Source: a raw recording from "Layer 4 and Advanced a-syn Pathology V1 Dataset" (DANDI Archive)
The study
Alpha-synuclein preformed fibrils, which seed Lewy-like aggregates, were injected into mouse primary visual cortex (V1), and neuronal calcium was imaged in vivo months later: layer 4 at 3-6 months in Scnn1a-Cre:GCaMP8s mice, and advanced pathology in Thy1-jRGECO1a mice.

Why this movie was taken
It is one of many runs collected to follow V1 activity after injection. It shows live mouse 1160, 4 months after injection; the file does not say whether it received fibrils or was a control. The run is labelled DG, read as drifting gratings; stimulus times are not stored. Left: two-photon fluorescence of GCaMP8s, targeted mainly to layer 4 excitatory neurons; it brightens when they fire and does not label aggregates. Right: same field, dF/F above each pixel's 30th percentile in this clip, 0% (black) to +82% (white); fine speckle is noise, embossed edges are tissue motion, dim pixels are damped. The clip is a 59.6 s excerpt (raw frames 317-916 of 1500, 10 Hz; 4 averaged per frame, so 0.4 s per frame), rigidly aligned and smoothed, with fixed contrast. Bleaching is uncorrected; spatial scale is not recorded; the view may be rotated or mirrored.

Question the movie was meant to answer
Which labelled V1 neurons change in calcium signal during the run, when, and are the changes isolated or shared?

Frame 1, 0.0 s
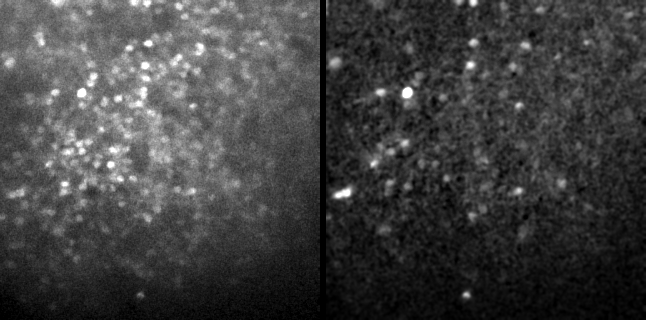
Layer 4 excitatory neurons of primary visual cortex receive thalamic input carrying the retinal signal, excite one another locally and pass activity mainly to layer 2/3. When such a cell fires, calcium enters through voltage-gated channels and binds GCaMP8s, which brightens within tens of milliseconds and fades more slowly, so each 0.4 s frame pools any spikes in a burst. In mouse V1, gratings typically recruit sparse, scattered subsets of cells, because neighbours differ in preferred orientation. Fibril-seeded alpha-synuclein aggregates could disturb this by altering synapses or excitability, but this mouse's treatment is unknown and aggregates are unlabelled, so the run can show activity, not its cause.

At the opening, the population is sparsely active. Dozens of labelled somata are visible, densest in one part of the field, yet only a minority stand above their own baseline. One soma is at or beyond the top of the dF/F scale, a close pair at the field's edge is also strongly elevated, and perhaps twenty others scattered between quiet neighbours are moderately or weakly raised. Many cells bright in raw fluorescence show little dF/F, so their brightness probably reflects expression or resting calcium. One frame cannot tell whether the active cells are responding to a grating or firing spontaneously.

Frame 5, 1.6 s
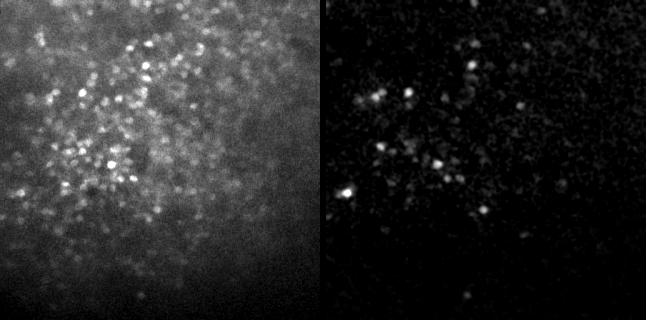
A second subset of layer 4 neurons joins the activity while part of the first fades, so the active ensemble turns over rather than the whole population rising together. Two adjacent somata in the densest region and one just beyond it brighten by 0.4 s. By 0.8 s they are joined by another soma beside that pair, one elsewhere in the dense region, and a partner close to an already raised cell. Such near-synchronous onsets suggest shared drive, probably thalamic input from a new grating or phase amplified by local excitation, but a spontaneous event would look similar.

Meanwhile, the initially brightest soma declines gradually, as do the isolated distant cell and one of the edge pair, consistent with less firing and calcium clearance. The other edge cell stays strongly raised, probably through continued spiking.

At 1.6 s fluorescence falls across the whole field, by about 10-13% in dim and bright tissue alike, and the somata stay sharp. Added background light should not scale with the tissue's own brightness, and lost focus should blur the cells, so reduced neuropil calcium or a change in overall signal gain fits better. Relative to their surroundings, most recruits hold their signal; only the adjacent pair has clearly faded, so much of the apparent dimming is shared by the tissue.

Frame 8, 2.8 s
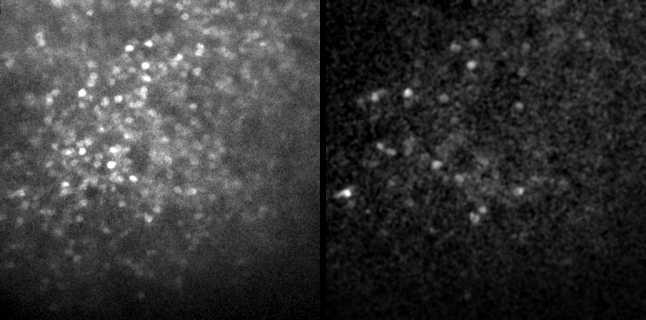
Activity keeps passing between individual layer 4 neurons while most of the earlier active set winds down. One soma in the dense region, weakly raised at 1.6 s, brightens by 2.0 s, holds to 2.4 s and then falls. This brief calcium transient suggests a short burst, whereas its brighter neighbour mainly declines. By 2.8 s two more somata rise outside the densest cluster: one beside a fading active cell, the other farther off among dimmer cells. Another near the top of the labelled area rises more gradually from 2.4 s. These staggered, mostly single-cell onsets fit neurons with different tuning or spontaneous firing better than one shared volley. The edge cell stays strongly raised, probably through repeated spiking.

Fluorescence also recovers across the field, by about 5% from 2.0 to 2.8 s in both dim and bright tissue. A fall and recovery that scale with the tissue's own brightness point to a distributed signal, such as neuropil calcium, or to overall gain, rather than added background light; the movie cannot separate these two.

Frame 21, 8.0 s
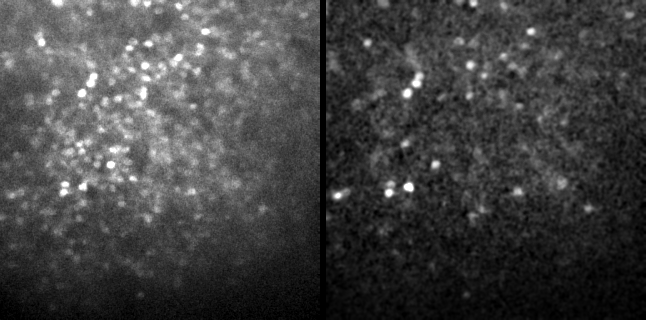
Layer 4 activity broadens into several small groups of neurons, reaching about 40 of 214 measurable somata near 6.8 s, still a minority. At 3.2-3.6 s, one soma near the top of the labelled area and another in the dense region brighten again, along with one of a pair below. The dense-region cell then holds until about 6.4 s and weakens most slowly.

At 5.6 s several separated somata switch on within one frame: one higher up, one in the dense region, and members of a trio beside the dense cluster. Their abrupt shared onset suggests common drive, thalamic or amplified locally. The trio then staggers: two close together lead, and the third is strongest at 7.2-8.0 s. Higher up, one soma peaks at 4.4 s, dims, then brightens again as an adjacent cell surges at 6.8 s, while a third strengthens more gradually. Shared input to cells with different tuning or latency could produce this mixture of common onsets and different time courses; spontaneous co-activity remains possible.

At the edge, the persistently active cell begins to fade at 4.0 s and is much weaker by 5.2 s, and its partner brightens by 7.2 s. The field-wide signal crests again at 6.8-8.0 s, as at 0-0.4 and 3.6-4.0 s, so the mild haze may include pooled neuropil activity.

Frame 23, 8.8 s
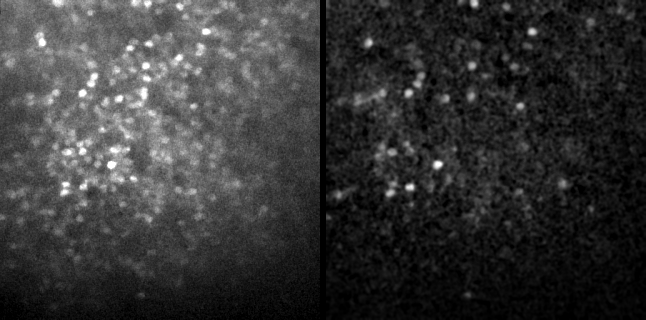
The two small groups of layer 4 neurons begin to wind down while scattered single cells take over, so the shared bouts end without recruiting the wider population. In the upper trio, the adjacent pair dims by 8.4 s, whereas the third cell, whose rise had been more gradual, stays strong until then and declines by 8.8 s. The trio beside the dense cluster weakens unevenly, its strongest member least, while the edge cell loses about half its signal. This suggests that firing slows at different times and calcium is being cleared, with the staggered timing preserved.

Against that decline, one soma in the dense region brightens steadily to become the strongest in this area, probably through continued spiking. Two separated cells higher up also rise, one already visible by 8.4 s. Because dF/F falls in the surrounding tissue, a field-wide rise does not explain these gains.

Several dense-region somata and an elongated signal to one side appear only at 8.8 s; slight tissue movement could contribute, so their activation remains tentative.

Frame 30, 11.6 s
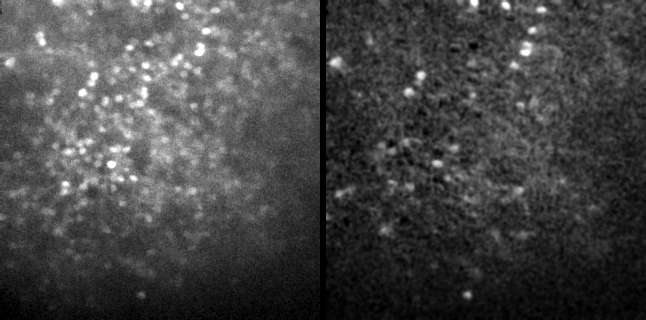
Layer 4 activity shifts again, from the dense region to small groups higher up, where separated neurons rise within about a second. The strongest dense-region soma holds to about 10.8 s and then declines. A near neighbour brightens abruptly at 9.2 s, dips, strengthens again at 10.4 s and then fades, so it probably fired more than one burst; this fast indicator alone should not take two seconds to clear. Several nearby cells that were tentative at 8.8 s persist beyond that frame, which supports real firing.

At about 10.4-10.8 s, a touching pair near the top of the labelled area begins a strong rise that lasts to 11.6 s, led by the member that had been quiet. A cell above it and one in a separate group strengthen by 10.8-11.2 s, and an isolated distant cell also climbs. This loose coincidence could reflect a shared stimulus reaching similarly tuned cells, or spontaneous co-activity; most neighbours stay quiet.

At 11.6 s the field-wide signal swells again, about four seconds after the last crest, as it also did near 4 s. Its texture suggests some tissue movement, so the edge cell that surges only then is probably active but less certain.

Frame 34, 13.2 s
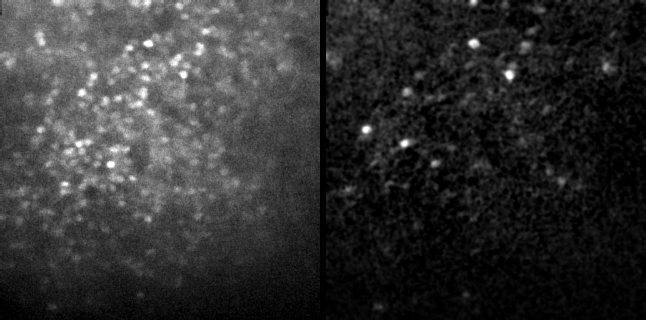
Layer 4 activity moves to a new, widely spaced set of neurons as the upper group switches off. A dense-region soma brightens abruptly at 12.0 s and stays strong to 13.2 s, so it probably keeps spiking beyond a single brief burst. The touching pair near the top fades over 12.0-12.8 s, and the isolated distant cell dims early too. Close to that pair, one soma starts rising by 12.4 s and becomes very strong by 12.8 s while its raised neighbour fades, another exchange between adjacent cells.

Two more somata, one higher up and one flanking the dense cluster, appear at 12.8 s and strengthen by 13.2 s. Near-coincident onsets in separated cells suggest shared input to scattered, similarly tuned neurons, though chance overlap remains possible. Their gains persist as the background falls sharply, which supports real firing.

The edge cell, uncertain at 11.6 s, stays strong at 12.0 s before declining, so that activation now looks genuine.

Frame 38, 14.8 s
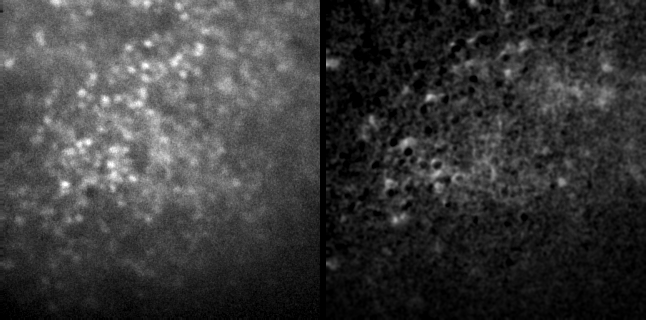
The scattered ensemble of layer 4 neurons winds down at different rates, with no new volley replacing it. The flanking soma that had just appeared loses about a quarter of its signal by 13.6 s and more than half by 14.4 s, faster than the two strong upper somata, which remain well raised at 14.4 s. The dense-region soma stays strong to 14.0 s and weakens only modestly by 14.4 s, more than two seconds after onset, so repeated spiking probably outpaces calcium clearance. A close neighbour joins it weakly by 14.0 s, and a separate soma far from the dense region climbs gradually through 14.0 s. Both stand out while the surrounding signal falls, supporting real but limited recruitment.

At 14.8 s, dark soma-shaped holes and blurred raw cells indicate that brain movement, probably partly axial, has shifted the imaged plane, so the sudden loss of active somata cannot be read as silencing. The diffuse rise is equally ambiguous. Displaced tissue must distort it, but an arousal-, movement- or stimulus-related neuropil response could contribute, since the field has already swelled about every four seconds.

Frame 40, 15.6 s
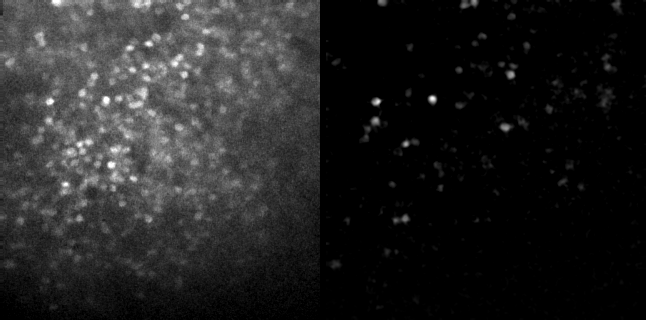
As the brain settles back into the imaging plane, a sparse, scattered set of layer 4 neurons is active, so the displacement at 14.8 s neither accompanied lasting silence nor gave way to a population-wide volley. By 15.2 s somata are sharp again, and a few separated cells stand out: two close together on the flank of the labelled area, one between them and the upper group, one higher up that was active before the movement, and one beyond the dense cluster. Except in that upper cell, these signals were weak or absent at 14.4 s, so several neurons switched on within 0.8 s; their exact order is hidden.

Their courses then diverge. The intermediate cell and the upper of the flanking two strengthen relative to their surroundings by 15.6 s, which supports continued spiking. The cell beyond the dense cluster, strongest at 15.2 s, already fades, as after a brief burst, although the background drop exaggerates its loss.

The diffuse haze outlasts the blur: it is undiminished at 15.2 s, when focus has returned, and fluorescence then falls by nearly a fifth across dim and bright tissue at 15.6 s. Displacement alone therefore does not explain it; widespread neuropil activity or a change in overall signal gain fits better. Shared visual drive or arousal could have helped recruit these cells, but spontaneous firing is also possible.

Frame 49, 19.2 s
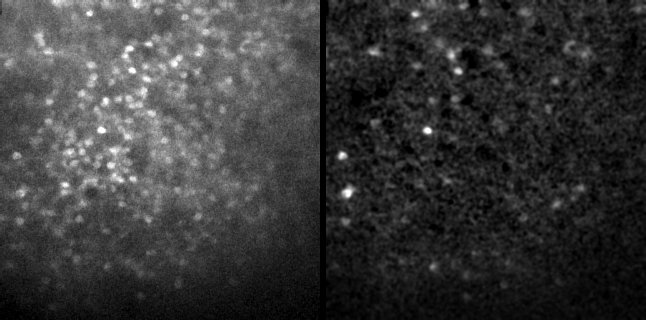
Layer 4 activity passes gradually from the flanking and intermediate neurons to a few of their neighbours. The intermediate soma loses most of its signal from 16.0 to 17.6 s, and the upper flanking cell fades faster than the lower, suggesting that firing slows at different times in each. A soma just below the intermediate cell appears by 16.8 s and climbs from 18.0 to 19.2 s, which suggests accumulating spikes rather than one burst. A cell higher up, visible at 16.8 s, also strengthens, joined by a neighbour from 18.4 s. A dense-region soma instead peaks around 16.8-17.6 s and fades.

This staggering fits differently tuned cells or spontaneous firing better than a common volley. Two cells on the outer flank then become strong by 19.2 s, the lower only faintly raised at 18.4 s. Renewed haze and dark soma-shaped holes indicate slight tissue displacement, so these late gains are less secure than the central cell's sustained rise.

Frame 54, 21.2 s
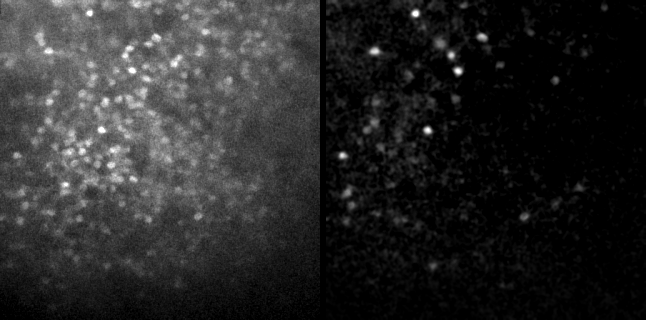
Layer 4 activity shifts toward the upper part of the labelled area while a few neurons already active keep firing. The central soma stays strong for the full two seconds, so repeated spiking probably balances calcium clearance. Of the two outer-flank cells, the lower falls to about half its peak at 20.0 s and then holds, while the upper remains strongly raised to 21.2 s; that persistence makes both of their earlier, uncertain gains look genuine.

A separate upper soma, faint at 19.2 s, climbs to a strong signal by 20.0 s and holds. By 20.8 s, three more upper cells gain together: the lower of a close pair brightens further while its partner stays strong, the topmost soma strengthens, and another appears beside them. Slight tissue movement at 20.4 s probably dimmed the first two briefly, exaggerating this synchrony, but both exceed their 20.0 s levels and persist as the surrounding signal falls at 21.2 s. Shared visual input to similarly tuned cells could explain the cluster, as could spontaneous co-activity.

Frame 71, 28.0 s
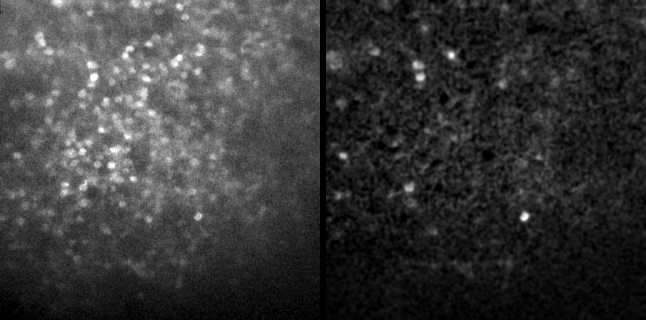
Layer 4 activity thins to a few persistent neurons, then reappears in separate small groups. Much of the upper cluster weakens by 22.4 s. A concurrent field-wide drop exaggerates this, but several cells stay weak as the field recovers at 23.6 s, so their firing has probably slowed. The topmost soma barely declines before 24 s, and the upper member of the close pair strengthens again at 23.2 s as the lower keeps fading, so the two no longer share a course. The central soma falls to a weak signal, with a small renewed rise near 25.2 s.

The upper outer-flank cell instead becomes the strongest by 24.8 s and stays bright as the field falls at 25.6 s, suggesting a renewed burst of spiking; it weakens by 26.8 s.

At 28.0 s a touching upper pair, the upper cell of the close pair, a soma at the edge of the dense region and a well-separated cell beyond that region are all strong. Their rises are spread over about 27.2-28.0 s, so this is overlapping rather than strictly synchronous activity. Dark soma-shaped holes show slight movement at 28.0 s, but onsets before that frame and compact raw brightening support real activity. Shared visual input or spontaneous firing could explain the overlap.

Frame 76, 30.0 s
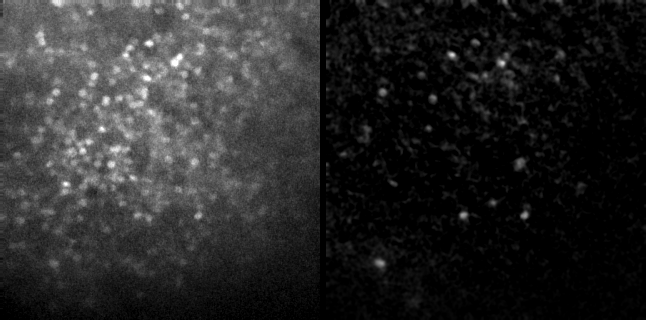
Layer 4 activity changes hands again: the touching upper pair and the cell at the edge of the dense region wind down while a few separated neurons become active. The upper member of the pair is gone by 28.8 s, consistent with the end of a short bout, while the lower lingers weakly. The well-separated cell beyond the dense region stays strong until 29.6 s and then weakens, so it probably fired for longer. The upper cell of the close pair remains raised throughout, apart from a blurred dip at 28.8 s, when dark soma-shaped holes indicate movement rather than silencing.

At 29.6 s, another upper soma and one on the flank of the labelled area brighten abruptly together, then decline by 30.0 s as the field also dims. This resembles a brief shared input, though chance overlap is possible. Two cells outside the dense cluster follow a slower course: one far from it climbs from a faint signal at 29.2 s, and another strengthens at 30.0 s. Their gains against a falling field support real firing.

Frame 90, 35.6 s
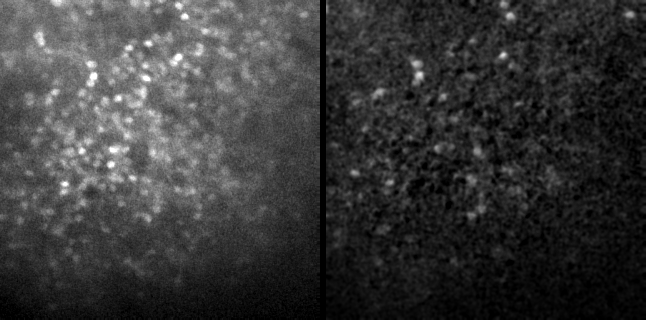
The earlier set of layer 4 neurons falls quiet, then activity returns in the dense region and passes to cells higher up. The field-wide signal drops sharply at 30.4-30.8 s, but most earlier active cells stay weak as it recovers at 32.0 s, so their firing has probably slowed. One flank soma instead intensifies through this trough, peaks near 31.2 s and remains raised at 32.0 s, which suggests continued spiking independent of the field.

By 32.8 s, two dense-region somata brighten. At 33.2 s the stronger gains further, its lower neighbour starts to fade and a cell beside it surges; this side-by-side pair then weakens by 34.8 s. Overlapping but staggered onsets suggest shared thalamic input or local excitation rather than one volley.

Higher up, a tight trio changes its leader: its lowest cell is active first, the middle joins by 34.8 s, and the upper two dominate at 35.6 s. Near the top, one soma and a far-off cell are strongly raised by 34.4-34.8 s; the first then dims. The compact raw brightening of the dense pair, trio and top soma supports real firing; any tissue movement at 35.6 s is slight.

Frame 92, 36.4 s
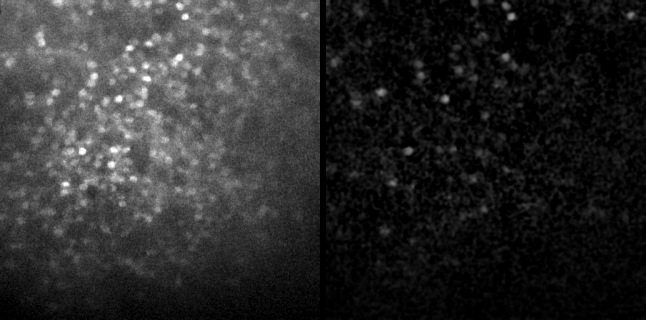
Layer 4 activity leaves the tight upper trio and builds in two separated neurons, another small handover rather than a population-wide response. The trio's two upper cells, dominant at 35.6 s, fade unequally: the topmost weakens by 36.0 s, while the one below holds longer and is dim by 36.4 s. Their firing has probably slowed, with calcium clearing at the end of a short bout, although falling background exaggerates the loss.

One soma between the trio and the dense region, and another within the dense region, instead strengthen in steps through 36.0 to 36.4 s. Both gain as the surrounding signal drops, and the dense-region cell also brightens compactly in raw fluorescence, so ongoing spiking is likely. Their distance and similar timing could reflect shared visual input to similarly tuned cells, or chance overlap of spontaneous firing.

A flank soma, the one near the top and the far-off cell remain raised as the haze and dark holes clear, so their activity outlasts the tissue movement.

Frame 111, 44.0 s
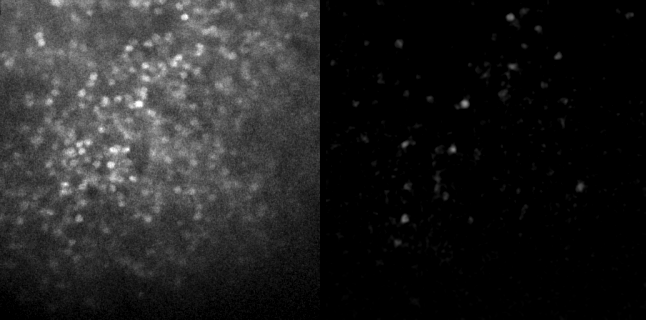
Layer 4 activity thins out, then recruits one of the broader sets of neurons in this clip before narrowing to a few cells again. The two separated somata that were strengthening at 36.4 s are weak by 37.6 s. A field-wide drop exaggerates this loss, but neither is strong when the field recovers at 38.8 s.

By then two members of the tight upper trio are active again, and at 40.0 s the upper of them dominates. Two somata at the lower edge of the dense region, an edge cell and several upper cells are also strongly raised. Several of these cells, including one at the lower edge of the dense region and the two trio members, were also active together at about 7-9 s, so part of an earlier set returns. Compact raw brightening supports real firing. Shared visual input or an arousal-linked rise in excitability could explain this overlap, though most neighbours stay quiet.

The set is largely dim by 41.6 s, when another dense-region soma switches on abruptly; it stays strong through 42.8 s, probably spiking repeatedly, then weakens. A central soma, faintly raised around 40 s, surges at 42.8-43.2 s and stays raised at 44.0 s despite another field-wide drop.

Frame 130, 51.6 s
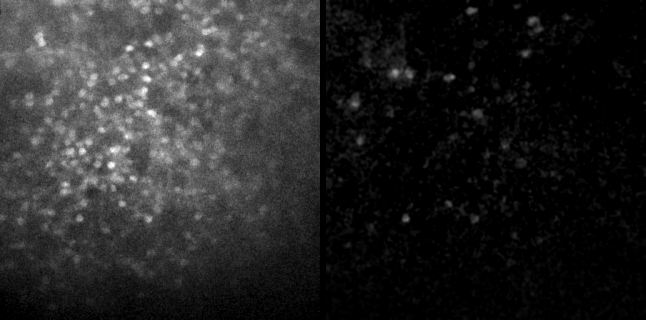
Layer 4 activity leaves the central and dense-region neurons and settles in a few cells higher up and along the flank, again without a population-wide volley. The central soma stays raised through 45.6 s and declines unevenly to a faint signal by 48.0 s. A dense-region soma peaks near 44.8 s and then fades, so firing has probably slowed in both.

An upper soma, moderately raised at 46.4 s, becomes very strong by 47.2 s. The cell just below it rises from 48.4 s as the first declines, and both weaken together after 49.2 s. Compact raw brightening supports real firing, and the staggered onsets fit local excitation or shared input with different spike timing.

A flank soma, a pair near the top and a cell below the dense cluster recur around the field-wide drop at 49.6-50.4 s, which exaggerates their dimming, so their firing is probably repeated or prolonged. Two adjacent flank cells stand out at 51.6 s; the patchy haze above them could be local neuropil activity or tissue shift, making their onset less secure.

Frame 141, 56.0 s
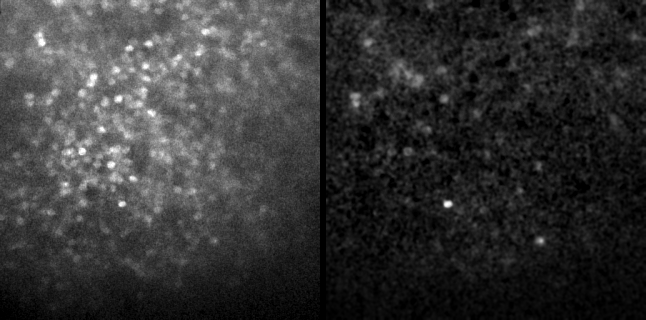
Layer 4 activity dwindles to a few persistent neurons before two separated cells stand out. The adjacent flank pair keeps its signal through the field-wide drop at 53.2-53.6 s, so its activation, uncertain at 51.6 s, now looks genuine and probably reflects repeated spiking. One member weakens first by 54.4 s. By 56.0 s the pair merges into a patchy haze that could be local neuropil activity or displaced tissue.

A soma near the top is strong at 52.8-53.6 s but nearly gone by 54.4 s, consistent with a short burst. A far-off cell active at the same time halves by 53.6 s and then partly brightens again at 54.4-54.8 s, which suggests renewed spiking rather than slow calcium clearance.

A soma below the dense cluster, weakly raised for several seconds, strengthens at 55.2 s and surges by 55.6-56.0 s with compact raw brightening, suggesting intensified spiking. Another isolated cell also stands out at 56.0 s. Shared input or chance overlap could explain both. The accompanying haze affects dim and bright tissue alike while somata stay sharp, so it resembles the earlier field-wide swells more than a large movement; weaker gains elsewhere remain uncertain.

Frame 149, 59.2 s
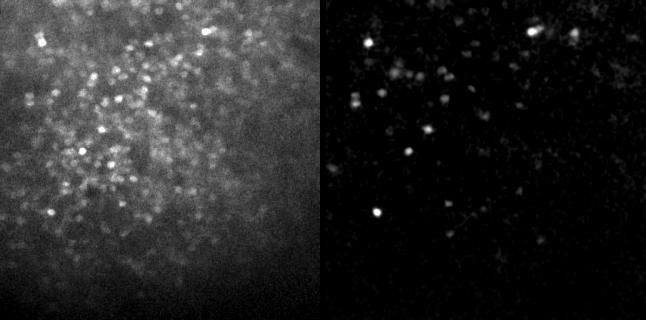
Layer 4 activity spreads from the cell below the dense cluster to a dense-region soma and separated cells at the margins, in overlapping rather than strictly sequential bouts. The dense-region soma rises at 56.4 s, is strongest around 57.2-58.0 s and then weakens; the cell below the cluster stays strong alongside it until 58.4 s and fades by 58.8 s. A flank soma also strengthens at 56.4-57.2 s. A lower flank soma switches on at 56.8 s and stays very strong to 59.2 s, suggesting repeated spiking.

Near the top, a touching pair emerges at 58.0 s and strengthens by 58.8 s, as an isolated upper soma surges from 58.4 s and a cell beyond the pair joins. This near-coincidence could reflect shared visual input or spontaneous overlap; the gains persist as the field dims at 59.2 s, and compact raw brightening supports real firing.

The patchy upper haze resolves into several weakly raised somata, so it probably included real cellular activity. Across the clip, changes are mostly isolated or shared by small groups, some of them more synchronous than chance, but without stimulus times or treatment, their cause remains open.

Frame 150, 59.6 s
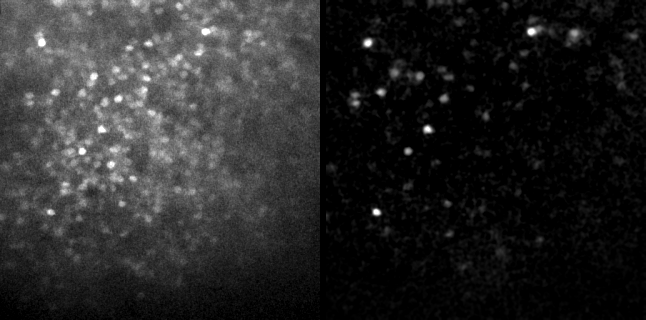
Layer 4 activity changes little in these last 0.4 s: the same sparse set stays active, with no new volley. The lower flank soma, the isolated upper soma and the brighter member of the touching pair near the top all remain strong, so the clip ends before their bouts do. Residual calcium or further spikes could sustain them over so short an interval.

Small differences within the set continue the staggered pattern. A soma above the densest region brightens while its lower neighbour dims slightly, and the weaker member of the touching pair fades as its partner holds. These opposite changes in adjacent cells suggest separate firing histories rather than one common drive, although each is only a single-frame step. Surrounding signal recovers slightly, so the faint gains in a few upper cells and the weak patches below the flank soma are not secure evidence of recruitment.

